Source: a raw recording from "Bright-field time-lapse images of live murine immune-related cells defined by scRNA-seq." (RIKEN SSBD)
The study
The depositors filmed single live mouse cells in bright field (Nikon Ti2-E, 20x objective), then isolated each with an automated cell picker and profiled it by single-cell RNA sequencing, which gave its type. One set covers three cell lines (T cell, leukemia, hematopoietic progenitor); the other covers primary peripheral blood mononuclear cells (CD4+ T, CD8+ T and B cells).

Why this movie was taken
It is one of many recordings in a collection that pairs label-free movies with sequencing-defined cell types, and was not chosen for any event. It shows one primary blood cell later typed as CD4+ T. No treatment, stimulus or control is recorded; medium, temperature and substrate are unknown. There is one greyscale panel and no fluorescent marker: brightness is optical contrast and depends on focus. There are 30 frames, 1 min apart, from 0 to 29 min, in one focal plane. The field is 32 x 32 µm, enlarged 4x (bicubic) from 100 x 100 pixels to 0.08 µm per pixel, so fine detail is limited. Contrast is fixed; no frames were dropped or averaged. The crop appears re-centred on the cell, so travel across the dish cannot be read.

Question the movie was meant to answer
What do the outline, size and internal texture of this cell look like over 29 min, and do they change?

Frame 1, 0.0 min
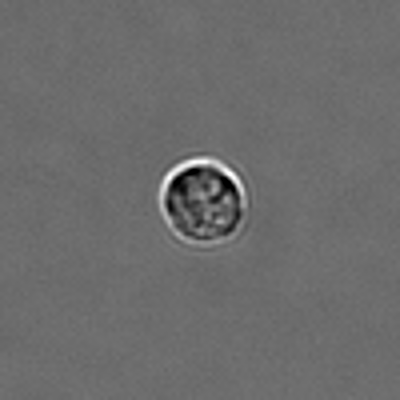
This is a single mouse CD4+ T cell from the blood, the helper lymphocyte that circulates until its receptor meets a matching peptide on MHC class II. In such cells, a nucleus with clumped chromatin usually fills most of the volume, leaving a thin shell of cytoplasm with a few mitochondria and vesicles. A contractile actin cortex under the membrane, tied to it by ERM proteins that are already active in resting leukocytes, helps keep the cell symmetric (PMC7073024). Chemokine or antigen signals loosen and polarise that cortex, producing a leading edge and a trailing uropod, while growth after activation takes many hours. With no recorded stimulus, the half hour mainly tests whether the cell holds its resting form or spontaneously remodels its surface and contents.

At the start the cell looks quiescent and unpolarised: it is about 6.6 µm across, the size expected of a small resting lymphocyte, with no lamellipodium, uropod or bleb. It is not perfectly round, being about 7% longer than wide with one flattened flank, so its cortex is already slightly uneven. The closed margin suggests an intact membrane, although bright field cannot prove viability. The patchy interior probably combines heterochromatin with overlying organelles, and no nuclear border can be separated from them. The rim is bright along one side and fades on part of the other, which could come from tilt or focus, so I would not read it as polarity.

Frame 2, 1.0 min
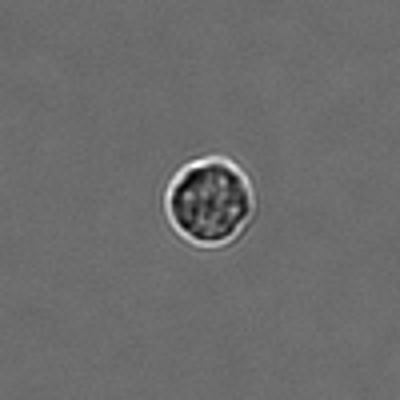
The cell keeps its size and is no more elongated than a minute ago, but its surface irregularities have changed: the margin now has a low bulge at one end and, about a third of the way round, a blunt corner beside a flattened stretch. Cortical tension is set mainly by myosin II pulling on actin, which in other animal cells turns over within a few tens of seconds (PMC6080608), so one minute is ample for shallow local yielding and tightening. That is my guess here, and neither feature amounts to a lamellipodium, a detached bleb or a uropod.

The interior has also been redrawn: the curved bright and dark pattern has given way to a few separate bright spots near the periphery. Organelles may have moved, but a loosely attached cell rolling, or a small focus shift, would expose different contents and could also bring an existing irregularity into profile. The rim is now more even in brightness, which supports treating its earlier asymmetry as optical. Whether the bulge grows or fades should help separate these explanations.

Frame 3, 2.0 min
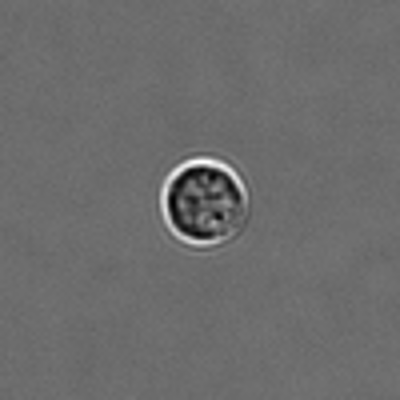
The cell has drawn its bulge and corner back into a rounder contour within a minute, so those features were transient, as expected of a cortex whose tension keeps restoring a sphere, or of a cell that has rolled. One sector of its margin now differs: the dark inner band breaks off and the bright rim fades into a pale, faintly bounded zone, roughly where the flattened stretch lay if the cell has not turned.

This sector may be thin, organelle-poor cytoplasm, such as a low bleb where membrane has lifted off the cortex or a small actin-filled lamella. Either would bend light weakly, but an edge tilted out of focus could look similar. The rest of the cell keeps its contrast and size, which argues against gross lysis.

The interior has changed again, into short dark bars and a compact dark spot near the pale sector. Such wholesale redrawing each minute fits rolling or focus change combined with organelle movement, and I cannot separate them.

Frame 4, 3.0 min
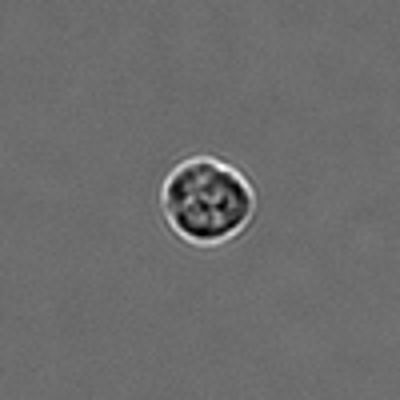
The cell is deforming its surface again: after one rounder frame, its margin has a blunt corner, and a flattened flank runs from it to a shallow notch marked by a bright point on the rim. It has lengthened by about 7% toward that corner with hardly any loss of width, making it about 10% longer than wide. This recurrence suggests the cortex is not simply settling back to a sphere. Uneven actomyosin tension could make such a shape, with the notch as a stiffer or more contracted patch beside a yielding one, though a fixed irregularity rolling into profile remains possible.

The pale sector beside the corner has regained its dark inner band and continuous rim, so it was not lasting membrane damage. If it was thin cytoplasm or a low bleb, refilling or retraction within a minute would be plausible, since blebs in other cells recover on that timescale. A smaller gap in the dark band now lies on the opposite side, which also fits rolling or tilt.

The interior is redrawn once more, with two dark spots near the centre. The cell shows no sustained front or uropod.

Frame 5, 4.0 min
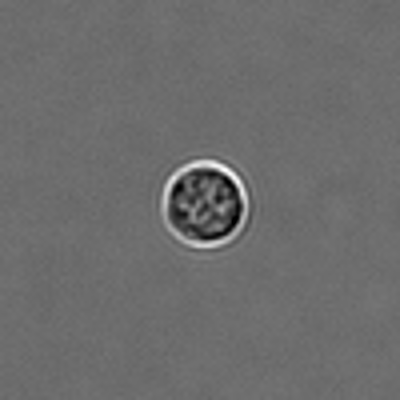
The cell has rounded up again: within a minute the corner, flattened flank and notch have all gone, leaving an almost circular profile, about as regular as at 2 min. Its long dimension is also roughly 6% shorter. Even cortical tension would pull a slightly distorted cell back towards a sphere, which shows a smaller outline at the same volume, so I would not read this as water loss. The alternation of lumpy and round frames probably reflects local actomyosin yielding and recovering. The corner, flank and notch lay side by side, so a rigid cell rolling that one sector out of profile would also lose them together, and I cannot exclude it.

The rim is continuous, and the gap in the dark band opposite the old corner has filled. A paler stretch remains at a different place on the margin, perhaps organelle-poor cytoplasm. The interior now looks more finely mottled, but it partly resembles the last frame if the cell has turned by about 40° in the plane. The match is only a little better than chance; if real, it favours reshaping, because turning in the plane would carry the corner round rather than hide it. No deformation has yet lasted long enough to establish a front.

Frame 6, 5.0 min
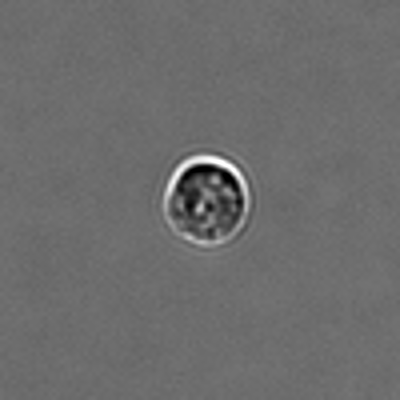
The cell has become lopsided along one axis. It has stretched slightly into a blunt egg, about 2–3% longer than a minute ago, which is a milder distortion than at 3 min. The slightly narrower end has a thick, bright rim over a dark inner crescent, while the opposite half has lost most of its dark band and has a thin, faint rim with one flattened stretch.

A steeper or taller edge bends light more strongly, so the cell may now be thick at the narrow end and shallower at the other, as when cytoplasm shifts or part of the cortex relaxes. This could be an early attempt at polarity, but I see no lamellipodium or uropod, and a cell tipping relative to the focal plane would also brighten one side. The rim was at least as lopsided at the start, on much the same side, which favours tilt or lighting for the brightness. The small change in outline still suggests some reshaping, though an egg-shaped cell turning remains possible.

Inside, discrete bright and dark spots replace the mottling, including a bright spot between two dark ones near the centre. The closed margin and similar size argue against rupture or gross swelling.

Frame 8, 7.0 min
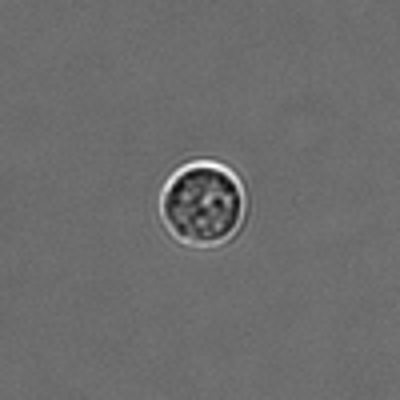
The cell has lost its egg shape and rounded up again, so the lopsidedness did not develop into polarity. It passed through one more lumpy form first: at 6 min a blunt corner stood out beside a straightened flank, with another flat stretch roughly opposite, and by 7 min all of these had smoothed into a nearly circular outline. The long dimension is about 4% shorter while the width is unchanged. This second return to a sphere favours a cortex that yields locally and is then pulled taut, probably by actomyosin, though a turning cell could contribute.

The dark crescent has thinned into a more even band, broken only by a small gap near the former flat flank. The rim remains brightest on the same side while the interior is redrawn around it. A thick end on a rolling cell should have moved, so I now give more weight to tilt or lighting than to the thick-and-thin cytoplasm I suggested at 5 min.

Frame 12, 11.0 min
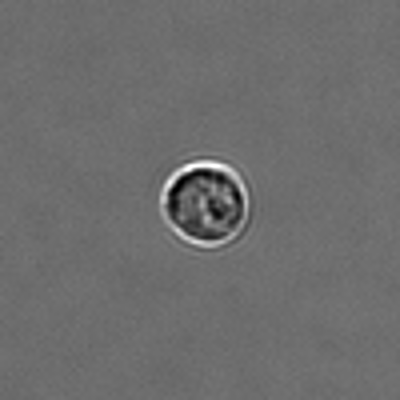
The cell goes on deforming and rounding up without polarising. From its round form at 7 min it pushes out a blunt corner beside a flattened flank at 8 min, is nearly circular again at 9 min, and by 11 min shows much the same corner and flank on the same side. A patch of cortex that repeatedly yields or tightens there, or a weak attachment to the dish, could explain this return. An irregularity brought back into profile by rolling could too. From 10 to 11 min, however, the interior matches best if the cell has turned by about 40° in the plane, more closely than nearly all unrelated views of it match. Turning in the plane would only carry an existing corner round, so the second corner probably formed in that minute, and perhaps on a different patch of cortex from the first.

At 10 min a different sector, next to the brightest rim, swells slightly and goes pale as its dark inner band breaks up; the band is restored a minute later. That would suit a low bleb filling and retracting, though tilt could imitate it.

By 11 min a compact dark cluster lies off-centre, probably overlapping organelles or chromatin. Overall size is essentially unchanged, with no sign of growth, swelling or lysis.

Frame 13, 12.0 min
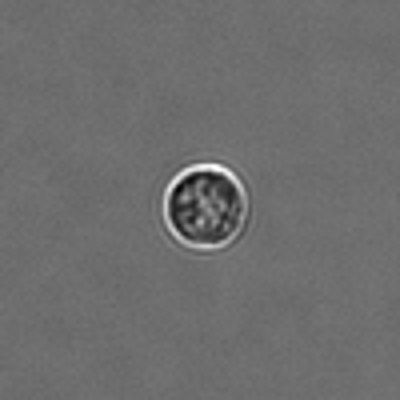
The cell has rounded up once more, so the corner and flattened flank seen at 11 min lasted no longer than the earlier ones. The outline is nearly circular and about 4% narrower across the former corner, with its other dimension unchanged. Cortical tension restoring a sphere would do this without loss of volume. If a weak attachment had been holding that corner, it has let go or turned out of profile.

On the opposite side the rim has dimmed and the dark inner band has broken into small spots, beside a slight inward kink. This may be a thin or locally yielding patch of cytoplasm, but the margin stays closed, and a tilted edge would look similar.

The compact dark cluster has been replaced by mottling spread through the cell. It was therefore probably a chance overlap of organelles or chromatin in that view, rather than a lasting body. The rim stays brightest on its usual side, again suggesting an optical cause.

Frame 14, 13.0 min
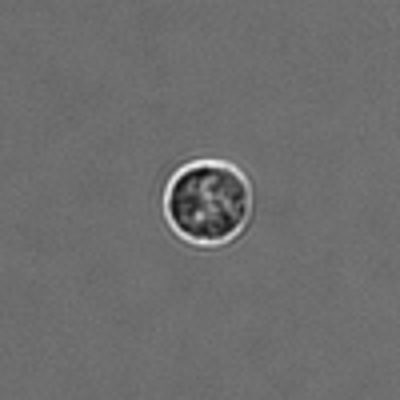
The cell has nearly held its orientation over this minute, because its interior can be followed: a bright spot off-centre and a hooked bright band leading toward the middle keep their arrangement, turned in the plane by only about 10°. The hook is broader, and another bright spot near the margin has faded. Organelles or chromatin folds could produce these features, and their persistence argues against a large roll in this interval.

The margin has changed slightly against that steadier interior. The inward kink has given way to a short, straight, faint-rimmed flank, and the cell is about 4% broader across it, close to the frame-to-frame variation. Local cortical relaxation is therefore a better guess than rotation, though tilt or focus could contribute. The dark inner band has partly re-formed beside the flank but has paled in the neighbouring sector. No protrusion or polarity has developed.

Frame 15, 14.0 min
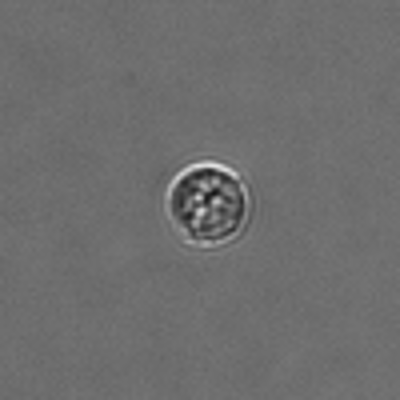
The cell has probably yielded at one new patch of margin while the flank that loosened a minute ago has tightened. That flank is curved again, with a continuous dark inner band. About a third of the way round, the dark band steps inward and the rim fades into a pale gap. A low bleb, with clear cytoplasm between lifted membrane and cortex, would look like this, as would thin organelle-poor cytoplasm. Tilt or defocus is a strong rival, because the rim has dimmed all round, by nearly half on average, and most on the half that holds the gap.

The interior is now several crisp bright spots around a dark branched centre, in place of the single spot and hooked band. One of these spots lies near the old one, but the pattern as a whole cannot be matched to the last view, so I cannot tell whether the cell has rolled. With the rim thinner and the interior sharper together, a focus shift probably exposes different organelles or chromatin, and I would not read this as condensation. The roughly 4% narrowing across the former flank may be partly optical too.

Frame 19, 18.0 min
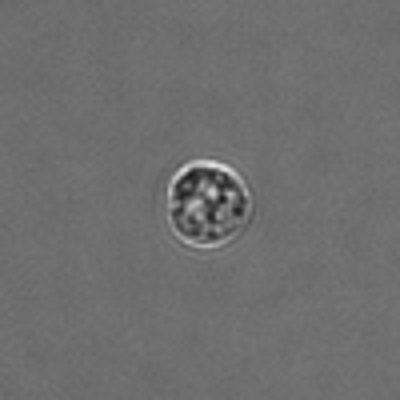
The cell keeps yielding at one patch of margin after another, and one patch now persists across two frames. By 15 min the pale gap has closed, but the outline has become angular, with straightened flanks and a faint rim nearby. At 16 min a new sector, about a third of the way round from the old gap, has lost its bright rim and dark band. It is still pale and grainy at 17 min, then partly regains its edge by 18 min.

Thin cytoplasm or a low bleb that is slowly retracted would fit. The dark crescent and much of the mottling can be matched between 16 and 17 min after a turn of only 10–20° in the plane, so a large roll between them is unlikely. A steady tilt could produce both the crescent and the pale sector, and the rim has stayed dim overall since 14 min, so focus may exaggerate the pale patch.

At 18 min that crescent has broken into coarse dark patches, probably overlapping organelles and chromatin viewed differently, and the flank beside it is flatter. The cell is at most slightly longer, with no sustained front, swelling or lysis.

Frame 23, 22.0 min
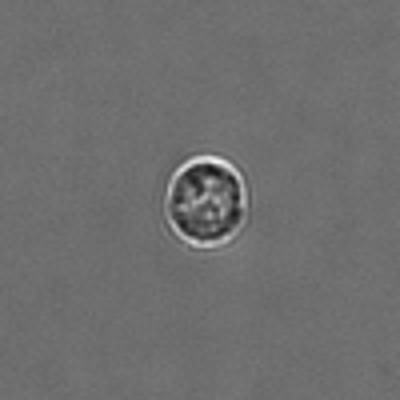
The cell takes its most three-cornered shape so far and then smooths into a clear oval, still without a lasting front. At 20 min it narrows to a blunt point beside a flattened flank. By 21 min the point lies about a quarter-turn around the margin, between two straight flanks, with a faint rim on the opposite side. By 22 min these corners are gone, leaving a smooth oval with two similarly blunt ends. It is 2–3% longer than at 18 min but also slightly narrower, so it is now 8–10% longer than wide, about as elongated as at 3 min.

Uneven actomyosin tension, tightening in one patch and yielding in another, could move the point this way. So could a cell with one fixed corner rolling a quarter-turn, and the interior offers no landmark to decide.

At 19 min, before the point appears, nearly half the cell pales and the outline is already somewhat oval, as far as the faint edge can be traced. That pale region is too broad for one low bleb, so tilt or focus is likelier. The dark band and rim are nearly continuous again at 22 min, arguing against lysis.

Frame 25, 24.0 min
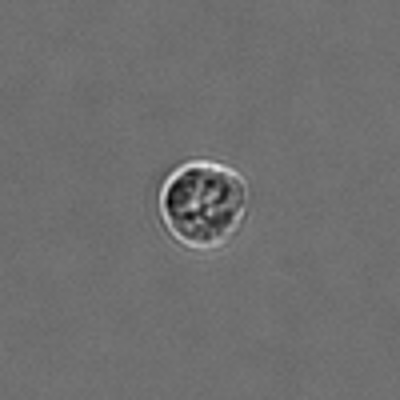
The cell appears to push out a low, organelle-poor cap, its clearest candidate yet for a bleb or small lamella. The smooth oval of 22 min first gains a blunt corner beside a flattened flank at 23 min, with dark contents still reaching the corner. By 24 min the corner remains, but those contents sit inward from a thin, faint margin, leaving a pale crescent between. The bright rim stops abruptly at one edge of this crescent, while the rest stays mostly sharp, so tilt alone explains it less well.

Pressure lifting membrane off a weakened cortex would leave such a clear gap; actin pushing a shallow protrusion could look similar. The brightest interior spot and part of the pattern around it can be followed between the two later frames, moving about half a micrometre away from the cap relative to the outline. The match is modest, but it argues against a large roll and fits a cap that extends while the contents stay behind.

Elsewhere, an end that had paled at 23 min regains its rim. The cell is about 6% wider than at 22 min and 4–5% shorter, which suggests reshaping rather than swelling. Whether the cap grows or retracts will test for a lasting front.

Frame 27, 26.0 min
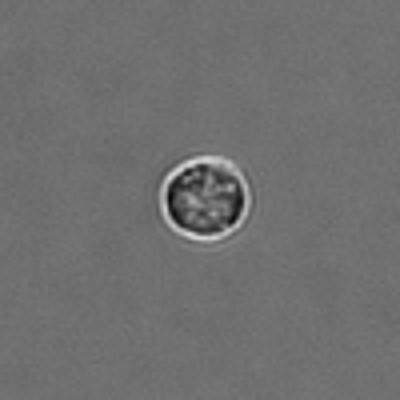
The cell has taken back its pale cap, so this was not the start of a lasting front. By 25 min the outline is nearly circular, and dark contents again reach a continuous rim where the clear crescent had been. The interior pattern survives this minute with a turn of no more than about 10°, so the cap was probably drawn in rather than rolled out of view. In other cells, a bleb is retracted as actin and myosin reassemble under the lifted membrane; in mouse killer T cells depleted of the actin nucleator Arp2/3 this takes about half a minute (PMC7028084). That timing fits here, although a small actin-driven protrusion could withdraw as fast.

By 26 min the margin bulges slightly about an eighth of a turn away, with a pale wedge between the dark contents and the outer edge. A small inward step of the rim at this site a minute earlier may be its start. This could be a second low bleb on neighbouring cortex; the interior cannot be matched from 25 to 26 min, so the same weak patch turned into a new position is also possible. The rim is now almost evenly bright all round, so its earlier one-sidedness probably depended on how the cell was tilted or focused. The softer interior suggests that focus has also shifted, so the wedge is less certain than the earlier cap. Overall size is essentially unchanged.

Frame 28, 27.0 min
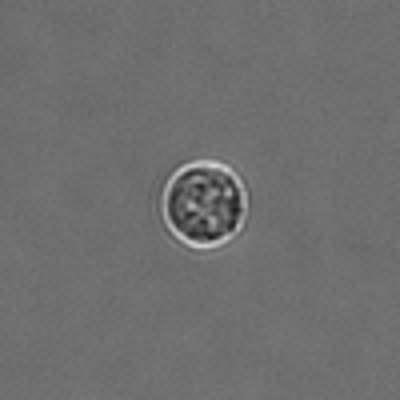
The cell has drawn in its second low bulge within a minute, this time probably without rolling. Three bright spots, one near the margin by the former wedge and two deeper in, keep nearly the same positions relative to one another and to the cell's centre, so a large turn is unlikely. Meanwhile the pale wedge has closed to a continuous, narrow rim, although the dark inner band there is only partly re-formed. Actin and myosin reassembling under a lifted membrane could do this. The rim is thinner and the interior crisper overall, so a focus change may exaggerate it.

The cell is about 6% narrower along one axis and 4% longer across it, which fits reshaping better than volume loss. Beside the former wedge, a stretch of rim has faded and the dark contents step slightly outward, next to a flattened flank. Local cortical yielding is possible there, but no sustained front has formed.

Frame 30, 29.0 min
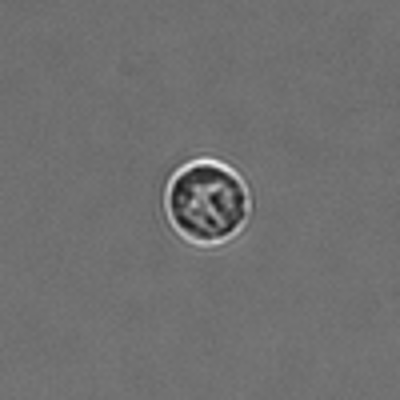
The cell flattens and then rounds up once more, ending the half hour without polarising. At 28 min one side is flat and the straight flank near the former wedge has sharpened, so the cell is about 4% broader along one axis and 4% shorter across it. By 29 min both flats have bowed out again, leaving only a blunt corner where the first lay. Uneven actomyosin tension relaxing would fit, but the three bright spots are lost at 28 min, so rolling cannot be excluded.

The sector near the former wedge still has pale contents under its rim at 28 min and regains a dark band by 29 min, perhaps as thin cytoplasm refills. The interior goes from fine mottling to a branched bright pattern within a dark crescent, probably chromatin and organelles seen at another angle or focus.

Over 29 min, then, outline and texture change repeatedly while size stays nearly constant. That fits a resting T cell with an intact, restless cortex, with no sign of growth, sustained migration or lysis.

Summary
A circulating CD4+ T cell is kept round by a contractile actomyosin cortex pulling against internal pressure around a large nucleus. Through 29 min this cell stayed compact, about 6.5 µm across, but its surface was restless. It began slightly out of round, gained a corner and flats at 1 and 3 min, and was almost circular at 2 and 4 min. It was mildly egg-shaped at 5 min and round again at 7 and 12 min. It was most elongated at 3 min and in the smooth oval of 22 min, about 10% longer than wide each time; at 20–21 min it instead narrowed to a blunt point, giving a three-cornered shape. A pale cap at 24 min, the best candidate for a bleb or small lamella, was gone by 25 min, and a fainter bulge at 26 min had closed by 27 min. By 29 min the cell was nearly round with one blunt corner. Local cortical yielding followed by recovery of tension probably explains this cycle. In a few intervals, including the loss of the cap, the interior pattern persisted, so a large roll is unlikely there; elsewhere rolling, tilt and focus shifts contribute to an unknown degree. No sustained front, uropod, growth or lysis appeared.

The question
The movie answers this partly. The outline is clear in most frames: a closed, nearly circular margin that deforms slightly and rounds up repeatedly (round at 4, 12 and 27 min; lumpy at 3, 11 and 20–21 min; oval at 22 min), though part of it is too faint to trace at 16, 17 and 19 min. Size shows no growth: apparent diameter falls by about 2% overall, and much of that follows a dimming of the rim that begins at 14 min and is probably focus. Single dimensions vary by roughly 4–7% between frames, often with one lengthening as the other shortens, but one plane cannot give volume. The texture is a coarse bright and dark mottling, usually within a darker peripheral band, and it differs markedly at 0, 4, 12, 22 and 29 min. The pattern can be followed from 12 to 13, 16 to 17, 24 to 25 and 26 to 27 min with turns of 20° or less, and less certainly from 3 to 4 and 10 to 11 min with an in-plane turn of about 40°. In most other intervals it cannot be matched, so whether the contents themselves move is not settled, because turning and focus also redraw them.

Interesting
1. The cell made a brief, organelle-poor cap at 24 min and lost it by 25 min while its interior pattern persisted. This could be a bleb or a small actin protrusion in a cell with no recorded stimulus. I am moderately sure of the cap and unsure of its type. Membrane and F-actin labels at 1–2 s intervals would separate them, since a bleb's membrane moves out before actin arrives. Blebbistatin would help, but blocking Arp2/3 would be ambiguous, because lowering it makes mouse killer T cells bleb (PMC7028084).

2. The blunt point changed position by a quarter-turn between 20 and 21 min. A travelling patch of cortical tension or a rolling cell would both fit, and my confidence in either is low. Imaging myosin II together with a nuclear dye in 3D would show whether the cortex moves relative to the nucleus.

3. The interior kept its arrangement in some intervals (12–13, 16–17, 24–25 and 26–27 min) and was lost in most others. The cell may alternate between weak attachment and turning; this is a guess. Fast z-stacks with chromatin and mitochondrial dyes, comparing adhesive and non-adhesive dishes and a fixed-cell control, would test it.

